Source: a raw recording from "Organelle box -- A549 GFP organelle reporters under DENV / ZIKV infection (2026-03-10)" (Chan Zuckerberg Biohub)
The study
Live human lung adenocarcinoma cells (A549), each well carrying one GFP-tagged organelle marker, were imaged every 6 hours in two uninfected wells, a Dengue virus well and a Zika virus well.

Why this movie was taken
It is one field of many in a survey of organelle markers under infection, not chosen for what it shows. With this marker there are 16 Dengue fields (well C3), 15 Zika fields (D3) and 31 uninfected fields (A3, B3). Here, well C3 received Dengue virus. Left: GFP-tagged ACTB, marking the actin cytoskeleton, as the archive's maximum projection, which may not span the whole cell depth. Right: label-free phase reconstructed from brightfield, one plane. No channel reports which cells are infected. Four frames, at 0, 6, 12 and 18 h after the first; filming began a few hours after virus was added, exact delay and dose not given. 0.353 µm per pixel; no scale bar or clock. Fluorescence is shown with gamma 0.7 and can saturate; bleaching, drift and focus are uncorrected. Cells can move, divide or detach unseen between frames. Fields of one well may overlap and are not independent replicates.

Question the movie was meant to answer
Do the shape, number, actin signal or phase appearance of cells in a Dengue-exposed well change over 18 h, and does any change differ from uninfected wells?

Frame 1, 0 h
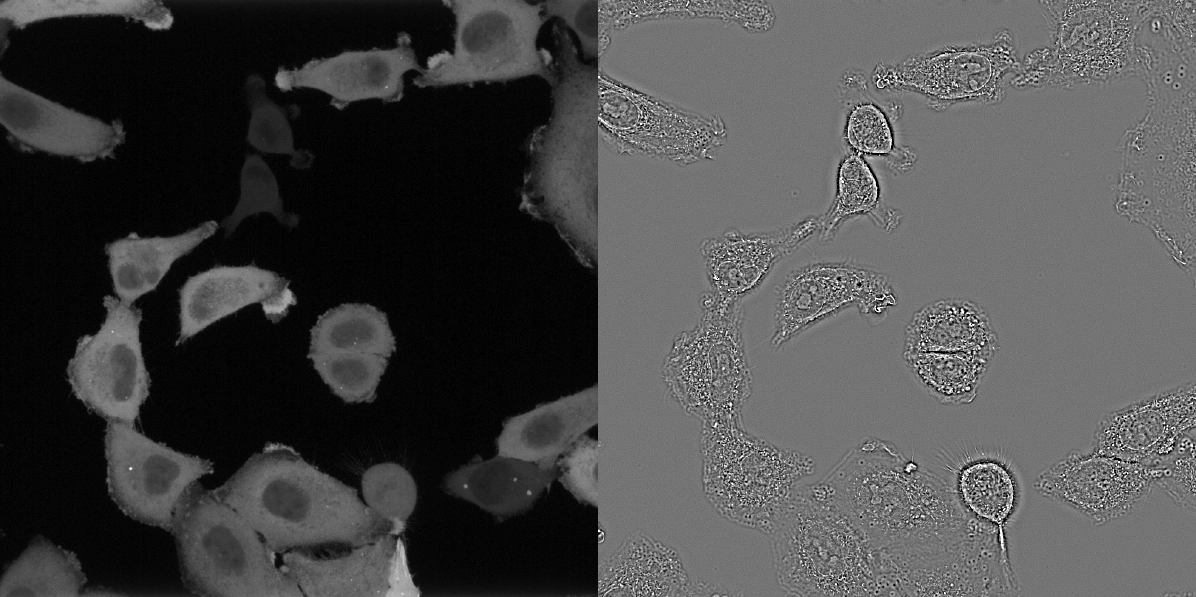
These A549 lung carcinoma cells crawl and hold their shape by cycling actin between soluble monomer and filaments. Filaments push out ruffles at leading edges and form the cortex beneath the membrane. GFP-ACTB reports both pools: here most signal is a smooth cytoplasmic haze, probably largely monomer and fine unresolved filaments, dimmer over the nuclei, with few distinct stress fibres. In other work, dengue virus replicates on remodelled ER membranes [PMC8540793], and intact actin is needed for its endocytic entry and for its release [PMC2930870]. The experiment asks whether exposure changes cell shape, number or actin over 18 h, but nothing here identifies infected cells.

The culture is sparse and looks active. Cells are spread or elongated, and several concentrate actin in ruffles at one end, such as the curved cell with a bright tip, suggesting protrusion, although thicker folds also brighten a projection. Two closely apposed cells with similar nuclei are probably recent daughters. A round, phase-dense cell remains anchored by fine retraction fibres and shows no nuclear outline. A narrow curved band inside it excludes GFP-ACTB, as condensed chromosomes would, so it is probably in mitosis and not detaching. Two compact, low-GFP cells still touch each other; they may be another post-division pair. Expression varies between cells, so dimness alone cannot indicate infection. I see no widespread blebbing or death at this baseline.

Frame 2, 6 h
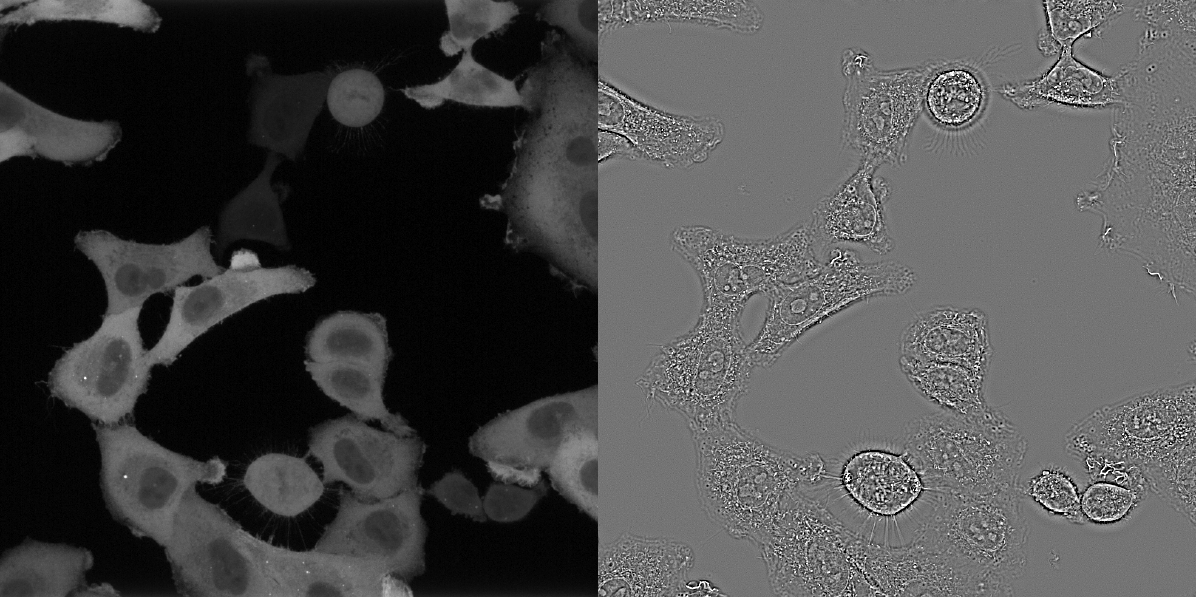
Cell division dominates this interval, so the population is still proliferating 6 h on. The large spread cell at the base of the clearing has rounded up, its cortex probably tensed by actomyosin, leaving actin-containing retraction fibres that hold its old footprint. A dim band across its middle, where GFP-ACTB is excluded, fits chromosomes aligned at metaphase. A second round cell at the top, beside the low-GFP pair, carries retraction fibres and a similar band, so it too is probably in metaphase. It sits close to where an elongated, ruffling cell lay, and is probably that cell, which would have given up its leading edge to divide. Where the earlier round cell stood, two spread cells now lie together, most likely its daughters, which supports the mitotic reading. To their right, two compact low-GFP cells replace one similarly dim cell, probably another division.

The original low-GFP pair has flattened and stays linked by a narrow process, as in post-mitotic respreading. Their footprints grew from about 260 µm² each to roughly 370 and 550 µm², so thinning could explain why their signal fell by about a quarter. The curved cell has elongated, touched its neighbours and now carries its bright ruffle on its flank, so protrusion has been redirected. I see no widespread collapse or blebbing, but this cannot exclude infection.

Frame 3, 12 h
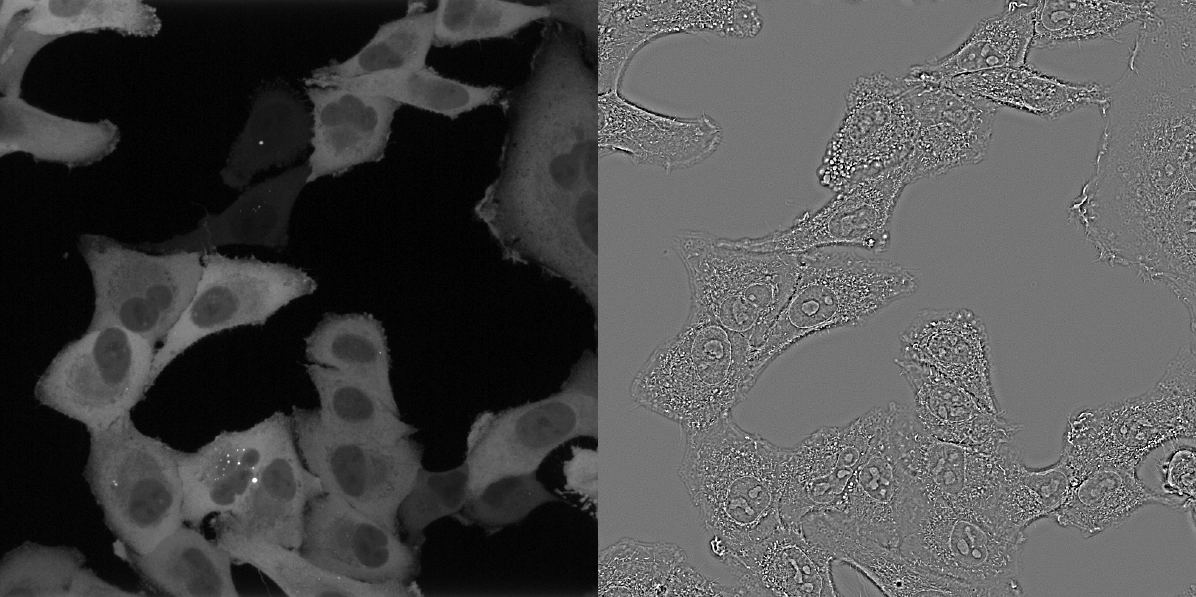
Mitotic cells have returned to interphase and rebuilt their adhesions. The metaphase cell at the base of the clearing is gone, and flat, GFP-ACTB-rich cytoplasm spreads across its site, probably its progeny. Beside an oval nucleus lies a lobed one with a small round body that contains its own nucleolus; the reporter is excluded from both. A row of granules between the oval and lobed nuclei hints at a boundary between two daughters, but I cannot see a membrane. The lobing could be a nucleus still rounding out after its envelope re-formed, or chromosome missegregation; one frame cannot separate them. The bright puncta there could be small actin-rich structures or reporter aggregates. Lobed nuclei also occur in uninfected wells, so they do not indicate dengue.

The upper round cell has also respread, leaving a cell with a multi-lobed nucleus; a second daughter may be among the neighbours above. The compact low-GFP pair has flattened too.

The curved cell has lost its flank ruffle and closed most of the gap to its neighbours, consistent with protrusion giving way to cell–cell contact. At the right edge a GFP-bright cell that was spread 6 h ago has rounded and left retraction fibres, so it is probably entering mitosis, though it is cut by the edge and early death remains possible. The giant flat cell near the same edge holds several nuclear bodies, one of them lobed, within what looks like a single cytoplasm. Widespread actin collapse is still absent.

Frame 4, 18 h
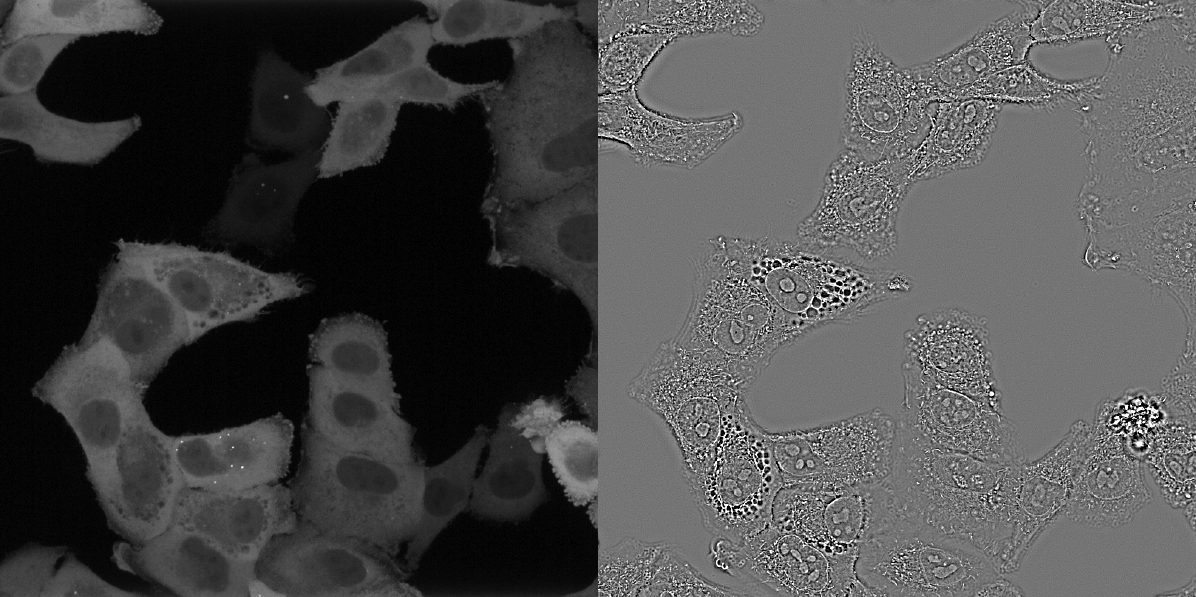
Three cells have accumulated large cytoplasmic vacuoles, the clearest change so far. In the tapered cell pointing into the clearing and in two cells below it, round bodies mostly 1–2 µm wide, the largest about 3 µm, crowd around the nucleus. The larger ones hold visibly less GFP-ACTB than the cytoplasm beside them, so they displace it. They are dark in phase where the dense nucleoli are bright, which suggests watery contents; lipid droplets have a high refractive index [PMC6027917] and fit less well, although one focal plane cannot exclude them. Swollen endolysosomes, macropinosomes or dilated ER are plausible. In other work Zika triggers such vacuolation [PMC7508361], and A549 cells vacuolate after a toxic lipid without any virus [PMC9267113], so the cause is open.

The vacuolated cells remain attached with intact nuclei and fine actin-rich edge projections, so vacuolation has not become collapse. One of them holds an oval nucleus at the site of the earlier metaphase cell and is probably its daughter. A clear border separates it from a sister-like cell with bright puncta, whose lobed nucleus is now one indented body. Cytokinesis therefore probably succeeded and the nucleus has since remodelled. The upper respread cell also shows a smoother nucleus. Neighbours, including the column of three, look little changed.

A reporter-poor seam now divides the giant flat cell at the right edge between two nuclei. Either it has divided, or two overlapping cells have become distinct.

Below it, an actin-bright, phase-dense blebbed clump probably marks a dying cell. The spread cell that stood there is gone from view, and a spiky GFP-bright cell lies adherent beside the clump. The clump could be that spread cell, or the earlier round cell or its progeny.

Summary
A549 cells cycle actin between monomer and filaments to build the cortex, ruffles and adhesions, dismantling much of that architecture to divide. GFP-ACTB reports both pools, so its smooth cytoplasmic haze is not a measure of filaments alone. At 0 h, cells were spread and ruffling, and one was rounded on retraction fibres with a chromosome-like band. By 6 h, two spread cells, probably its daughters, occupied its site, and two others had rounded, both with metaphase-like bands. By 12 h, flat interphase cells covered both sites, with lobed nuclei in each. The curved cell redirected its ruffle by 6 h, then lost it as it settled against its neighbours by 12 h. By 18 h, this cell, apparently the tapered one, and two below it had filled with perinuclear vacuoles while keeping their adhesion and actin-rich edges; one was probably a daughter of the 6 h metaphase cell. A blebbed clump at the right edge was probably a dying cell, and a seam had appeared across a giant multinucleate-looking cell. Most neighbours kept their shape and actin distribution.

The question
The movie answers this partly. Cell shape changed through division, respreading and contact, and GFP-positive cells covered 36% of the field at 0 h and 53% at 18 h; three uninfected fields also filled in, from about 45% to 61–83%. Movement across the field edge prevents a reliable count. The actin signal rearranged locally without collapse. Median GFP within cells fell about 30%, against 10–22% in those uninfected fields, but two other Dengue fields changed by −9% and +13%, so this is not a consistent Dengue effect; spreading, expression and bleaching all affect it. The clearest phase change is vacuolation in three cells, conspicuous only at 18 h: vacuole-sized dark bodies numbered 13–15 per frame up to 12 h and 75 at 18 h. The uninfected fields had 8–11 at 18 h, and no cell in them was filled in this way at any time. Their beaded cells carry phase-bright surface blebs instead, and one such body was present from 0 to 18 h, so blebbing alone is not a Dengue sign. Another field of the same Dengue well also shows a few cells with dark, GFP-poor vacuoles at 18 h; a third shows mainly surface beads. Vacuolation may therefore differ from control, but these fields share one well, infected cells are unmarked, and viral cause is not shown.

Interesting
Vacuolation was selective: neighbours sharing the same medium stayed largely clear, and the curved cell had been ruffling hours earlier. This could reflect uneven infection or individual stress. The vacuoles, 1–3 µm wide, are far larger than the roughly 90 nm spherules in which dengue copies its RNA [PMC8540793], so they are not those spherules themselves. I am confident of the vacuoles, not their cause. Blinded scoring across all Dengue, Zika and uninfected fields, then staining for viral protein, LAMP1, ER and lipid, would test this.

Nuclear lobing may resolve after mitosis. At 12 h the upper respread cell had a multi-lobed nucleus, and a cell at the lower metaphase site had a lobed nucleus with a small separate body. At 18 h an oval nucleus and a single indented one lie near those sites, which favours remodelling over lasting missegregation. A two-lobed nucleus elsewhere was already present at 0 h and persisted, and uninfected fields contain lobed nuclei too. I am moderately sure of the shapes, less of identity. H2B and membrane markers at minute intervals would separate the two.

GFP-ACTB puncta marked a few cells, including a dim one at 0 h and, at 12 and 18 h, the cell whose nucleus had been lobed; uninfected cells also carry them. They could be actin-coated vesicles or reporter aggregates; I cannot choose. Phalloidin and endosome staining could.

